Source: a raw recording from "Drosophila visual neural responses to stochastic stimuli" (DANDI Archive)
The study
The authors altered ion channel expression in single cell types of the Drosophila motion-detection circuit to ask how input timing sets speed tuning. Direction-selective T4 (light edges) and T5 (dark edges) cells compare signals from neighbouring points in space; T4 is excited by Mi1 and Tm3 and inhibited by Mi4 and CT1.

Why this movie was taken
It is one of many recordings comparing manipulated and control flies during visual stimulation; nobody chose it for what it shows. Optic lobe of a living female fly overexpressing the potassium channel slowpoke in Mi1; T4 and T5 express GCaMP6f (brighter when calcium rises). Left: fluorescence, fixed contrast. Right: dF/F against each pixel's 25th percentile in this clip, -100% (black) to +347% (white). It covers 0-59.69 s, the first 780 of 12762 raw frames, four averaged per movie frame (about 0.31 s, assuming 13 Hz; a header says 3 Hz). The stimulus shown is not stored; scale and orientation are unknown. Stored frames appear already motion-corrected; black margins and jumps may be artefacts (38 raw frames were moved back), and stripes or uniform flicker are probably stray stimulus light.

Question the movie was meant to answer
Does GCaMP6f fluorescence in T4/T5 change during the clip, where and when, and which changes are movement or light artefacts?

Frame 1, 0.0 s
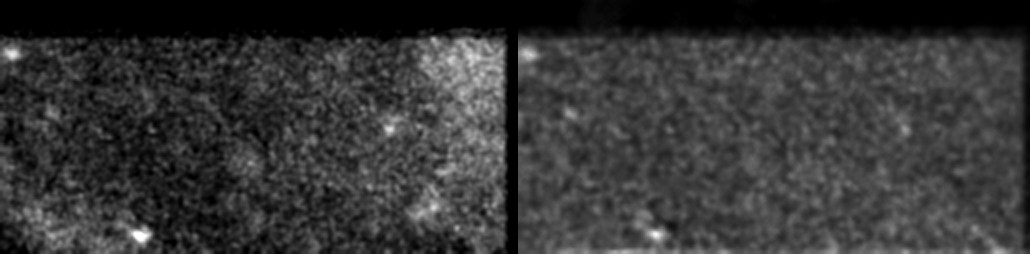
T4 and T5 neurons, the first strongly direction-selective cells in the fly's motion pathway, are being watched through their own calcium. From other work, T4 dendrites lie in the innermost medulla and T5 dendrites in the lobula, and both send axons to the lobula plate, sorted by preferred direction. T4 compares Mi1 and Tm3 excitation with spatially offset, slower inhibition from Mi4 and CT1, so the relative timing of its inputs sets which direction and speed drive it. Here Mi1 carries extra slowpoke, a calcium-activated potassium channel that probably shortens or reshapes Mi1's depolarisation. T5 should be spared direct effects, since its inputs are other cells, but GCaMP6f labels both types and this clip alone has no control.

At the start most of the labelled neuropil is near its resting calcium: dF/F is an even, grainy grey, slightly above zero as expected with a 25th-percentile baseline. A few compact spots, notably two near the tissue's edges, are bright and also above their own baseline, possibly active T4/T5 processes, although a small shift of a bright structure would look the same. The broad brighter region on one side shows little matching dF/F rise, so it probably reflects denser labelled processes rather than activity.

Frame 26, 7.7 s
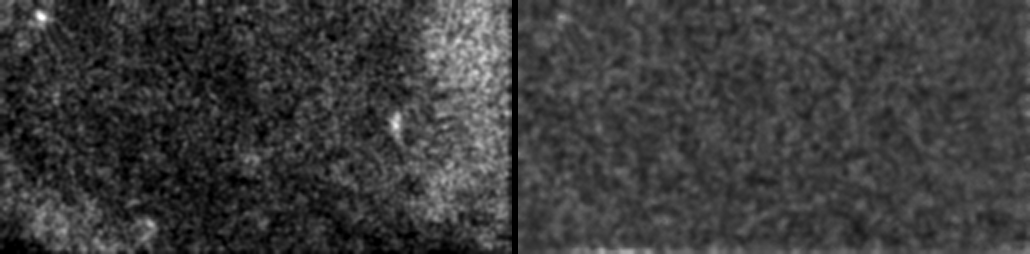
T4 and T5 settle to resting calcium within about 1.5 s and stay there through this interval, with no visible transient that outlasts the grain or spreads through the neuropil. From about 1.2 s dF/F is almost uniform, even though compact processes beside the dense neuropil and near the far edge remain bright in raw fluorescence. Their steady brightness probably reflects strong GCaMP6f expression or persistently high calcium, which a per-pixel baseline cancels.

The two bright spots of the first frame behave differently. The far-edge spot's dF/F disappears once the image is repositioned at 0.3 s, as misalignment predicts. The process near the lower border keeps its full dF/F after that repositioning, at 0.3 and 0.6 s, then dims over the next second. Misalignment does not explain that, so a small calcium decay after the recording or stimulus began is plausible, although settling focus would look similar.

Direction-selective cells are expected to be quiet without suitable motion. The stimulus is unknown, so this silence cannot be attributed to slowpoke in Mi1. The persistent dF/F strip along the lower border is probably an edge artefact.

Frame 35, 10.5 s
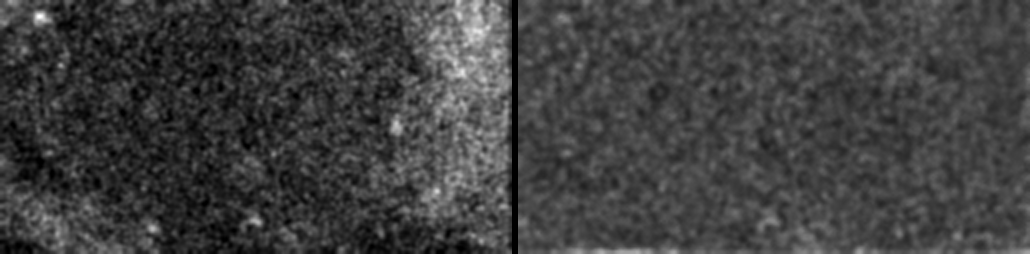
T4 and T5 remain near resting calcium through most of this interval: dF/F stays flat across the dense neuropil, with no coordinated rise such as many cells responding together would give. The dense region's changing fine texture has no lasting dF/F counterpart, so it reads as photon noise.

The one candidate response comes at the end and is local. At 10.5 s a small process near the lower border, indistinguishable from background until 10.2 s, brightens in raw fluorescence and about four standard deviations above its own quiet dF/F. A few T4/T5 branches are probably beginning to take up calcium there.

Movement is a weaker explanation. The far-edge spot, the lower corner and the dense neuropil keep their places and their appearance at 10.5 s, so nothing else shows a change of focus, and the flicker of the process beside the dense neuropil stays within its usual frame-to-frame noise. A single frame cannot settle it; whether the signal grows in the same place is the test.

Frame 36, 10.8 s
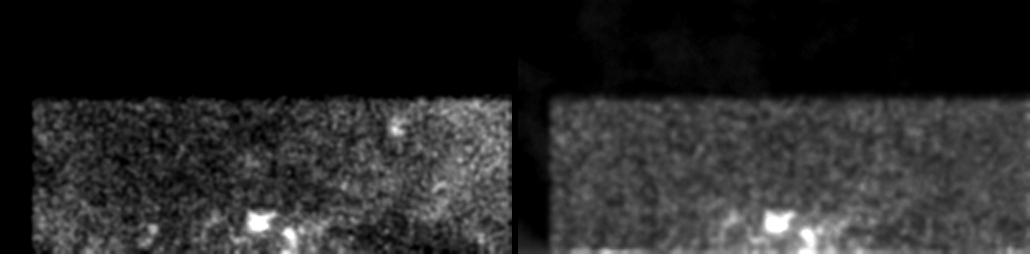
A few T4/T5 processes near the lower border have probably taken up calcium, now strongly: the faint candidate at 10.5 s is intensely bright in the same place. A neighbouring process, barely visible before, has lit up beside it, and both approach the top of the dF/F range. GCaMP6f can rise this much within about 0.3 s, so depolarisation opening calcium channels in a few branches is plausible. The rest of the visible neuropil stays near baseline, so the response is local.

The process beside the dense neuropil and the small one near the lower border keep their places and brightness, which argues against sideways slip, defocus or a uniform light flash. The large black margins are missing data, not lost calcium. They need not mean that the brain lurched: the alignment step may have been pulled by the flare itself.

Five other flies of this dataset, including one labelled as a control, have their largest comparable flares between about 11 and 13 s after recording starts, two of them without any such displacement. A shared visual stimulus is therefore the likeliest trigger. Nothing here ties the signal to slowpoke in Mi1.

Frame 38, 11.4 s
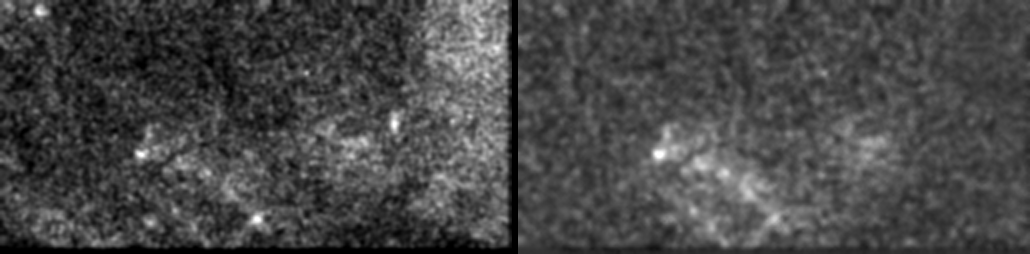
Calcium in the T4/T5 processes is probably advancing from the lower border into the tissue, as neighbouring cells are excited in turn. The cluster near the lower border is larger at 11.1 s, with smaller bright processes around it. By 11.4 s it has collapsed to a faint point in the same place, while a slanted band of processes farther in, with a bright point at its leading end, has risen in dF/F. GCaMP6f can fall substantially in 0.3 s, so decay behind an advancing front fits. The T4/T5 array is retinotopic, so a moving edge would excite it in this order.

A fainter patch near the dense neuropil is also raised, perhaps another set of branches of the same cells.

At 11.4 s the far-edge spot and the process beside the dense neuropil are as bright and sharp as before the flare and displaced by only a few pixels, so a large depth shift is unlikely, although a small tilt is not excluded. The dim upper zone at 11.1 s is averaging across missing data, not calcium loss.

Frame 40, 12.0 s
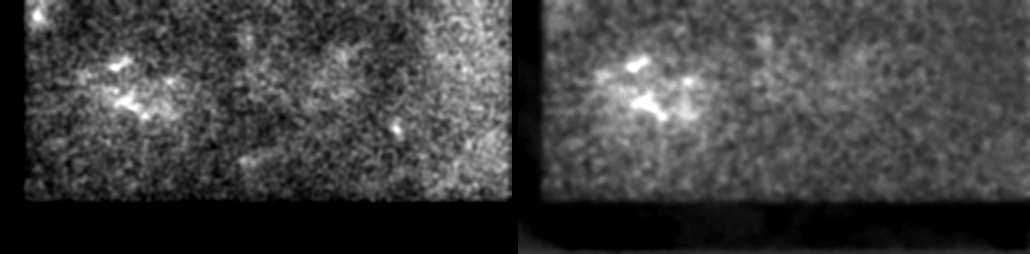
The wave of T4/T5 calcium probably continues toward the upper border, passing from one group of processes to the next. At 11.7 s a compact, lobed cluster flares near the top of the dF/F range while the slanted band vanishes. By 12.0 s the brightest fragments lie farther along the same path, and the earlier cluster persists dimly among them. New branches brightening ahead while older ones decay changes the outline without the tissue moving. Lobed, separate fragments suit terminals of individual T4/T5 cells.

The band's disappearance is what a front predicts: its processes are active only while the edge crosses their part of visual space.

The process beside the dense neuropil stays sharp throughout. The far-edge spot dims at 11.7 s and is back at 12.0 s, so a little local deformation or misaligned averaging is possible. At 12.0 s the image is again displaced, now the opposite way, as the active cluster has moved toward the other border; an alignment step pulled by the flare would behave like this. The dense neuropil shows no matching rise.

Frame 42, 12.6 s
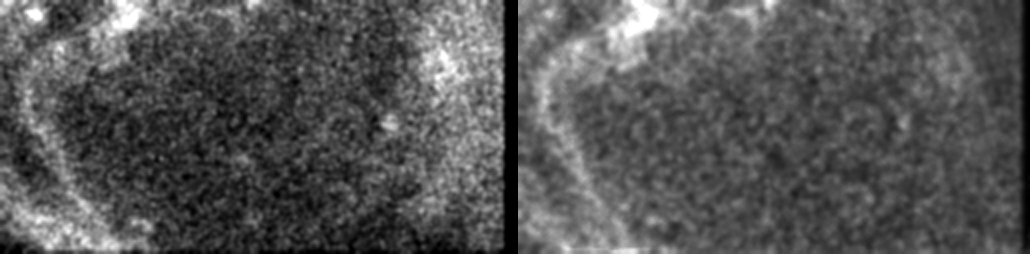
The T4/T5 response probably reaches the far end of its path, and now also fills an extended bundle or layer edge of labelled processes. By 12.3 s the active fragments form a compact cluster that by 12.6 s lies at the upper border, joined to a thin curved band running down to the lower corner around a weakly labelled interior. This is the widest dF/F rise so far. From the lower border to the upper one the activity has taken just under 2 s, a steady progression that a moving visual edge crossing a retinotopic array of cells would produce.

The curved band brightens along its whole length at once. It may be T4/T5 axons or the edge of a neuropil layer sharing the response; which one is unknown.

The far-edge spot is sharp at 12.6 s and the landmarks are shifted together by only a few pixels, far less than the cluster has travelled. Movement therefore explains little of it, although a slight tilt could help expose the band. The dense neuropil's dF/F stays nearly flat.

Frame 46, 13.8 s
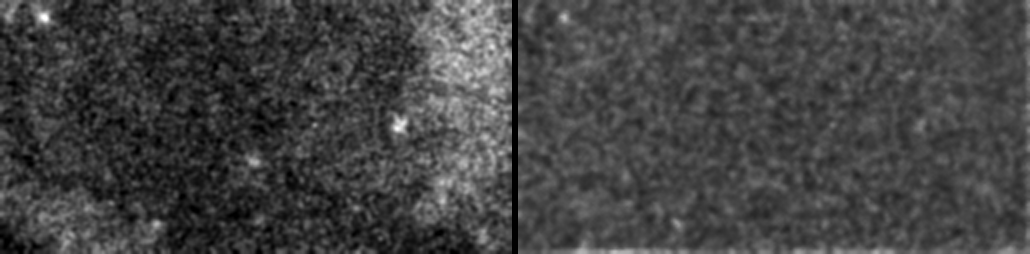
The T4/T5 response decays, and by 13.8 s the cells again look near resting calcium. The bright cluster shrinks at the upper border by 12.9 s, the curved band breaks up and is faint by 13.2 s, and both are essentially gone by 13.5 s. The band dims in place over about 0.6 s, a plausible pace for calcium clearance reported by GCaMP6f once the stimulus has left these cells' part of visual space.

The process beside the dense neuropil becomes clearer as the image returns to its usual alignment. The far-edge spot, however, stays bright throughout, so a general return to focus is not needed to explain the fading.

The 10.5–13.2 s sequence therefore reads best as one sweep of activity across T4/T5 processes, with modest image displacement on top of it. Direction-selective cells respond briefly as motion passes and then fall silent, and the flat dF/F by 13.8 s fits that. It says nothing yet about slowpoke's effect on Mi1.

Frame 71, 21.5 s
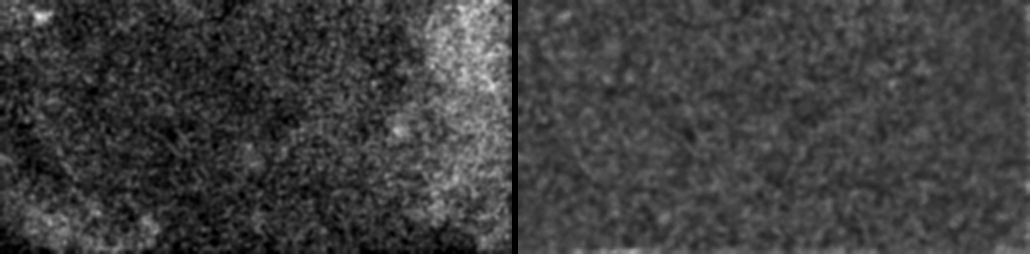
T4 and T5 remain near resting calcium, with no coordinated response: dF/F stays flat across the dense neuropil and the weakly labelled interior, and the strongly responding cluster does not reappear. Such silence is expected of motion detectors between passing edges.

The compact process beside the dense neuropil, the interior process and the far-edge spot flicker by about a tenth from frame to frame, with no trend and no relation to one another. That is the size and pattern of photon noise, so it shows neither calcium events nor focus drift.

One change does last. The darkest background is slightly brighter than before the 10.5–13.2 s sweep, and other flies of this dataset show the same step at the same time, much larger in some. Stray light from a brighter screen is the simplest reading. If so, the first sweep was probably driven by a light edge, the kind of motion T4 rather than T5 signals. Without the stimulus record, neither this nor any effect of slowpoke in Mi1 can be confirmed.

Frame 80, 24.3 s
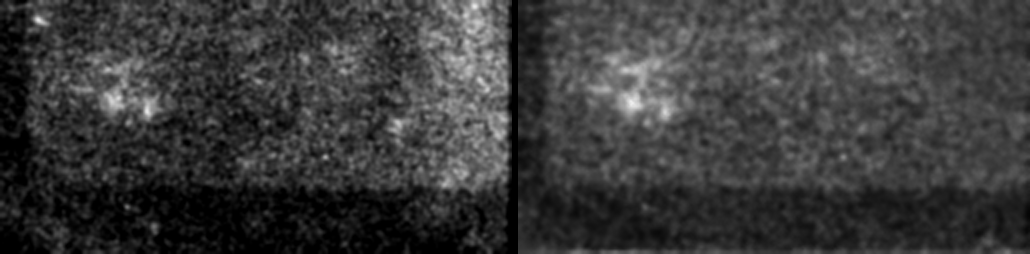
A second T4/T5 response has probably begun, again as activity passing across neighbouring processes toward the upper border. Until 22.8 s dF/F stays flat. At 23.1 s a small spot near the dense neuropil rises, by 23.4 s a faint slanted band crosses the weakly labelled interior, and by 23.7 s an elongated patch glows farther in. By 24.0 s two compact processes are near the top of the dF/F range, and by 24.3 s a dimmer, branched cluster occupies the same area.

These are places that also responded in the first sweep: the processes bright at 24.0–24.3 s sit where the cluster lay at 11.7–12.0 s. The same branches lighting in the same order argues for repeated excitation of one set of cells by motion in one direction. Other flies of this dataset, including the control, respond within about half a second of this time.

The far-edge spot holds its place and, apart from 23.7 s, its sharpness, so displacement is small; the darkened lower margin at 24.3 s is missing data. The dense neuropil shows no matching rise.

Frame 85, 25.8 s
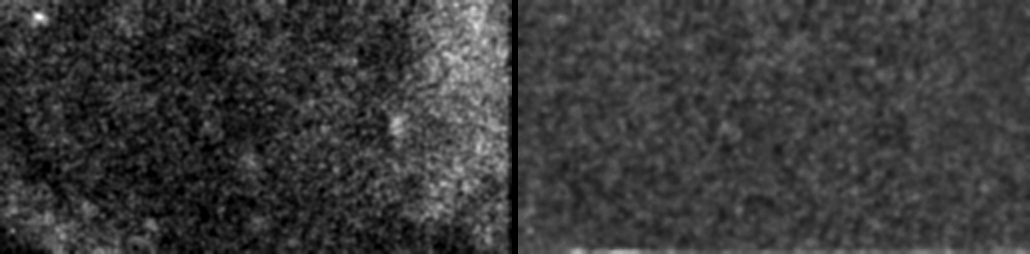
The second T4/T5 response ends as the first did, leaving by the upper border and returning to near-resting calcium. By 24.6 s the branched cluster has given way to a compact spot near that border with a faint trail behind it. The spot persists at 24.9 s in the same place, is barely detectable by 25.2 s and is gone by 25.5 s. Dimming in place over about 0.3 s is what calcium clearance reported by GCaMP6f would give. The first sweep also ended at this spot, so the same processes probably responded twice.

The far-edge spot and the process beside the dense neuropil are present throughout and sharpest at 25.5 s, as the small displacement ends.

The background is now darker than between the two responses, and it drops at about this time in the other flies too, so the screen has probably dimmed. A dark edge, signalled by T5, is therefore the likely cause of this response, whereas the first probably came from a light edge and T4. The flat dF/F at 25.8 s shows no lingering activity.

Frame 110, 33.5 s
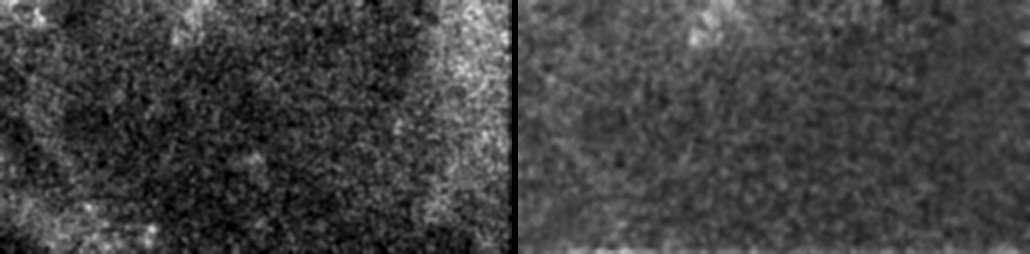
T4 and T5 stay near resting calcium until about 33.2 s, then a third response begins. Through the quiet stretch the process beside the dense neuropil only flickers within its noise, while one near the lower border brightens briefly in dF/F at 28.3 s and another at 28.9 s. Each lasts a single frame, so brief calcium entry is possible but unproven.

By 33.5 s a lobed patch with raised dF/F has appeared at the upper border. It does not lie where the first two responses left, but beside that place, closer to the dense neuropil. A neighbouring strip of processes is therefore being excited, as a different direction-selective group of T4/T5 would be: in the lobula plate, terminals with opposite preferred directions lie in separate layers (PMC5582866). A faint curved band also crosses the weakly labelled side.

The other flies of this dataset, including the control, also respond at about this time, and here the dense neuropil and far-edge spot stay in place and recognisable. An aroused network driven by the stimulus fits better than tilt, and the mild dF/F rise away from the dense neuropil is probably blurred fluorescence or extra screen light.

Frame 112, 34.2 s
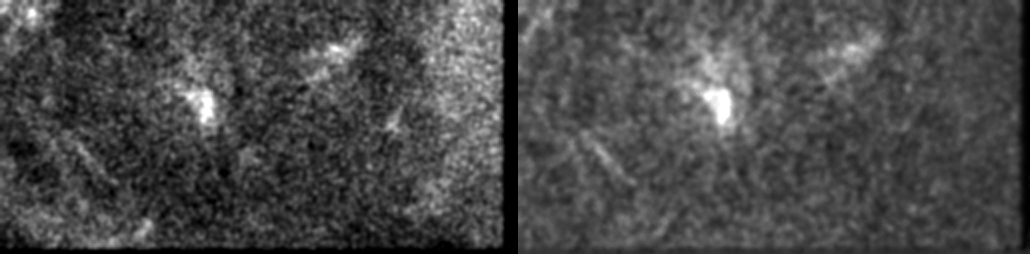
The third T4/T5 response is advancing from the upper border inward, opposite to the first two. At 33.8 s the patch there extends inward as a diffuse glow. By 34.2 s a compact, lobed cluster near the top of the dF/F range lies farther inside, with a faint trail behind it. A visual edge now moving the other way would excite the retinotopic array in this order, and its path is a strip beside the one used before, as cells with the opposite preferred direction would occupy.

The curved band narrows to a thin, straight process, and an elongated patch appears near the dense neuropil. The straight process may be an active axon or bundle, and the patch a second set of branches.

The far-edge spot, lower corner and dense neuropil move together by only a few pixels, a small fraction of the cluster's travel, and keep their usual appearance. That leaves little room for a depth shift, so calcium entry is the better explanation. The dense neuropil's dF/F stays flat, so whatever processes it contains do not visibly take part.

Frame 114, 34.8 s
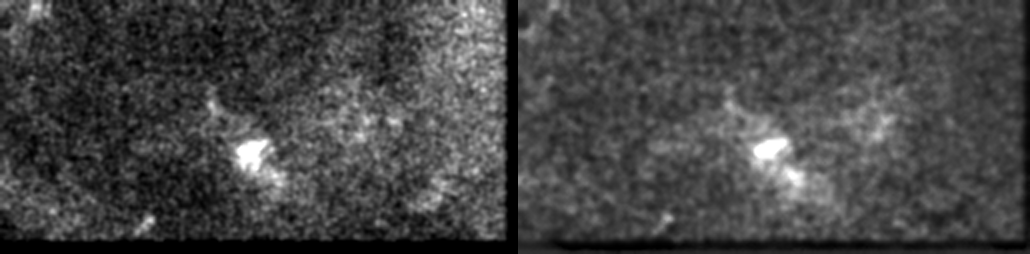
T4/T5 processes are being excited one after another toward the lower border. By 34.5 s the first cluster has changed outline almost in place, and a second has appeared beyond it, both near the top of the dF/F range. By 34.8 s the first has shrunk to a thin strand, while the second persists in place and a smaller patch has emerged farther along.

This refines my 34.2 s picture of one travelling cluster: separate, fixed sites light up in turn, each staying bright for roughly 0.3–0.6 s. A stimulus edge crossing neighbouring T4/T5 cells would produce exactly such a sequence, with GCaMP6f decay setting how long each site outlasts the edge.

The patch near the dense neuropil becomes diffuse and the straight process vanishes by 34.5 s, so those branches have probably fallen silent too. The far-edge spot and lower corner remain easily recognised with a small common displacement, and the widening lower margin is that displacement, not calcium loss. The dense neuropil's dF/F stays flat.

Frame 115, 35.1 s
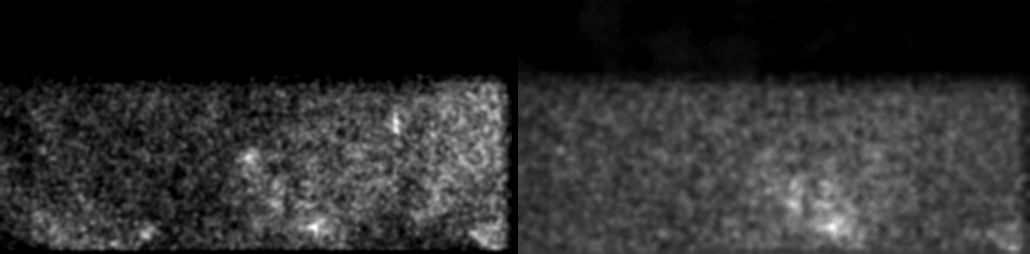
The wave of T4/T5 calcium has reached the lower border. The cluster that was near the top of the dF/F range at 34.8 s has faded. The faint point left near it in raw fluorescence is probably the small interior process that is always there, since it shows little dF/F. Farther along the path, a compact spot and a diffuse glow now show raised dF/F, more weakly than the cluster did. Old sites decaying while new ones rise ahead continues the sequence a moving edge would drive.

Alignment has shifted the image so far that the upper third is missing data, including the far-edge spot, so activity there cannot be judged. The shift comes just as the activity reaches the border, as it did at 10.8 s, so alignment pulled by the flare is as likely a cause as a lurch of the brain. The process near the lower border stays aligned and the process beside the dense neuropil is still sharp, with little dF/F. The dense neuropil that remains visible shows no clear response.

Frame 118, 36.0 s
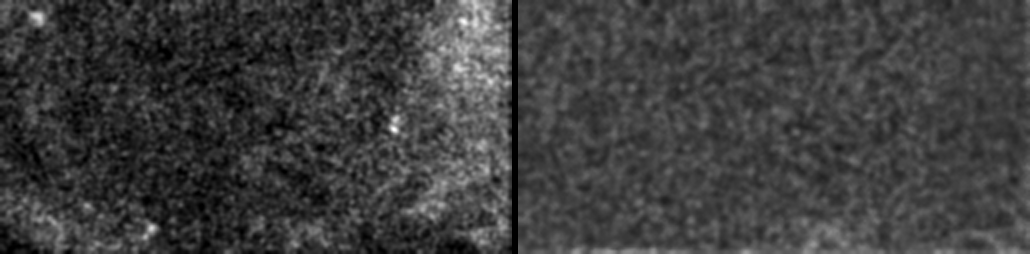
The third T4/T5 response ends at the lower border, and the cells return to near-resting calcium. By 35.4 s the diffuse glow has resolved into a compact process beside an elongated one, both with raised dF/F. The compact process sits where the first response began at 10.8 s, so the same branches have probably been excited in both sweeps, first on the way in and now on the way out.

Both fade sharply by 35.7 s, when part of the averaged frame already comes from the restored alignment; the dim upper zone is averaging across missing data, not calcium loss. By 36.0 s the far-edge spot and dense neuropil are back, and the process beside that neuropil is sharp, with flat dF/F. A faint dF/F patch remains where the elongated process was, as decaying calcium would leave.

The response lasted about 2.5 s from border to border. Its reversed order on a neighbouring strip makes opposite-direction motion the likely stimulus, although the stimulus record is missing.

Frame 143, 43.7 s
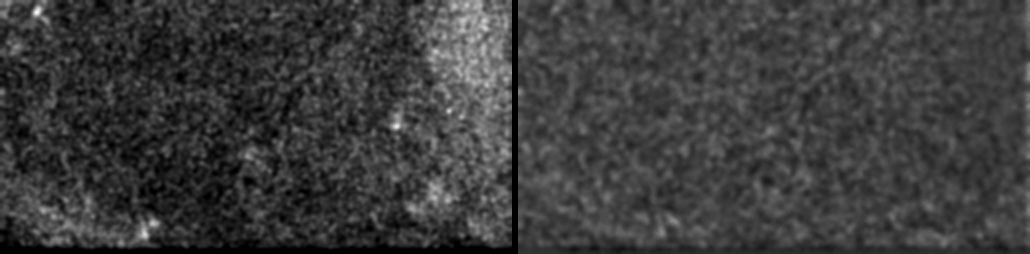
T4 and T5 stay near resting calcium after the third response, with dF/F flat across the dense neuropil and the weakly labelled interior. The patch left near the lower border at 36.0 s is gone by 37.2 s, as final calcium decay would predict.

The interior process and the far-edge spot flicker independently from frame to frame by about a tenth, so they give no sign that the brain is rocking. The darkest background is again brighter than it was before the third response, as it was after the first, and the other flies show the same step. The screen is probably bright again, so a light edge and T4 are the likely source of the third response.

The one candidate response is the process near the lower border, which brightens with a small dF/F spot at 39.7–40.0 s. Brief calcium entry there is possible, but it is also a little brighter on average than in the previous quiet stretch, so slow drift in focus could contribute.

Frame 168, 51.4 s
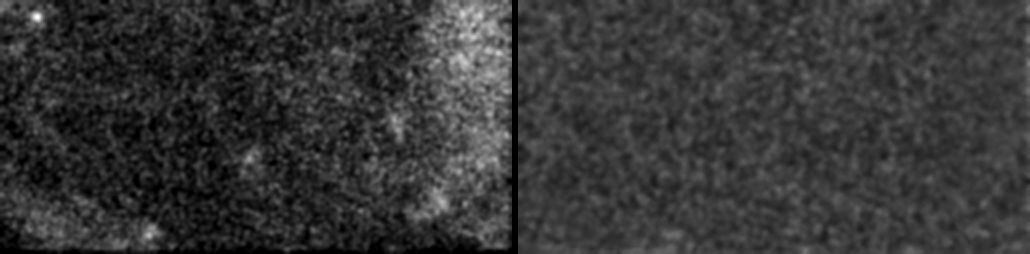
T4 and T5 give a fourth response at about 45.5–47.7 s, then return to near-resting calcium. It starts strongest, with a lobed cluster at the upper border at 45.5–45.8 s, in the strip where the third response began. By 46.2 s the activity has shifted toward the dense neuropil and a thin slanted process lights across the weakly labelled side. Compact spots then appear one after another farther in, at 46.5 and 46.8 s, and by 47.1 s a bright spot lies near the dense neuropil, nearer the lower border, with a second slanted process parallel to the first. By 47.7 s only a weak trace remains.

Several of these sites also responded in the third sweep, in the same order, so motion in the same direction probably drove both. The slanted lines may be active axons.

The background drops after this response, here and in the other flies, so a dark edge is likely and T5 should be the source. The landmarks stay within a few pixels. The bouts begin roughly 10–13 s apart and match those of other flies, so a stimulus schedule, not muscle, sets the timing. The process near the lower border is bright at 48.3–48.9 s without a clear transient.

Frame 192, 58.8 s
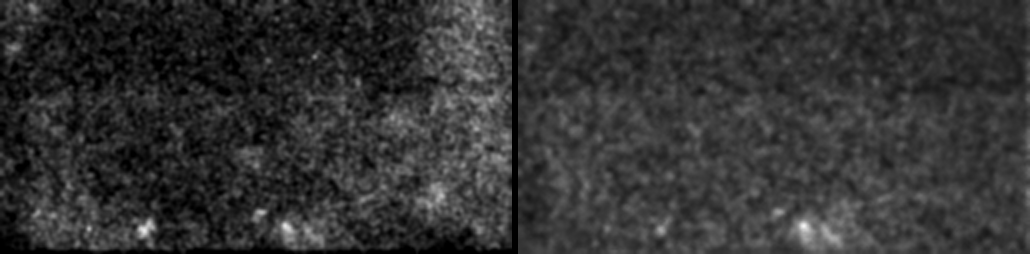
A fifth T4/T5 response begins at 58.8 s, after a quiet stretch. A lobed cluster with raised dF/F has appeared near the lower border, where the first response began and the third ended. It follows the earlier responses by the same 10–13 s spacing, and several other flies of this dataset are also responding or beginning to, so the stimulus is the likely trigger. The dim upper third, ending at a straight edge, is averaging across missing data and not calcium loss; it also explains why the far-edge spot almost vanishes.

Before that, T4 and T5 stay near resting calcium overall, but the process near the lower border brightens and stays bright from about 54 s, with a dF/F spot in most frames and fainter neighbours at 55.1 s. This is a lasting rise of several seconds rather than a brief transient. Sustained calcium elevation in that process is possible. However, the process beside the dense neuropil dims over the same seconds, so slow drift in focus fits at least as well, and neither can be tied to slowpoke in Mi1.

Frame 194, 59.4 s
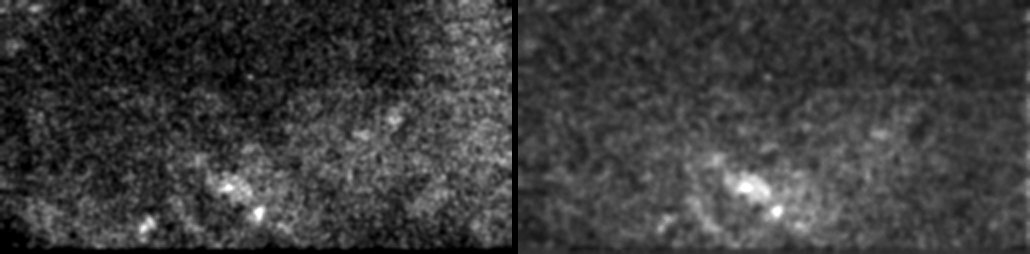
The fifth T4/T5 response is advancing inward from the lower border, as the first did. By 59.1 s two processes near that border reach the top of the dF/F range amid a diffuse glow. By 59.4 s one has almost vanished and its neighbour has shrunk, while a lobed patch has appeared beyond them toward the upper border, with small spots beside the dense neuropil.

This closely repeats the opening of the first response 48 s earlier: the processes bright at 59.1 s are those of 10.8–11.1 s, down to their positions. A chance movement would hardly expose the same branches in the same order, whereas a repeated stimulus would re-excite the same cells. The order is opposite to that of the third response, so the edge has probably reversed direction back.

The image is displaced as the cluster flares at the border, leaving the upper third as missing data at 59.1 s, but the process near the lower border stays aligned. The dense neuropil shows no matching rise, and the response cannot be compared with a fly lacking extra slowpoke from this clip alone.

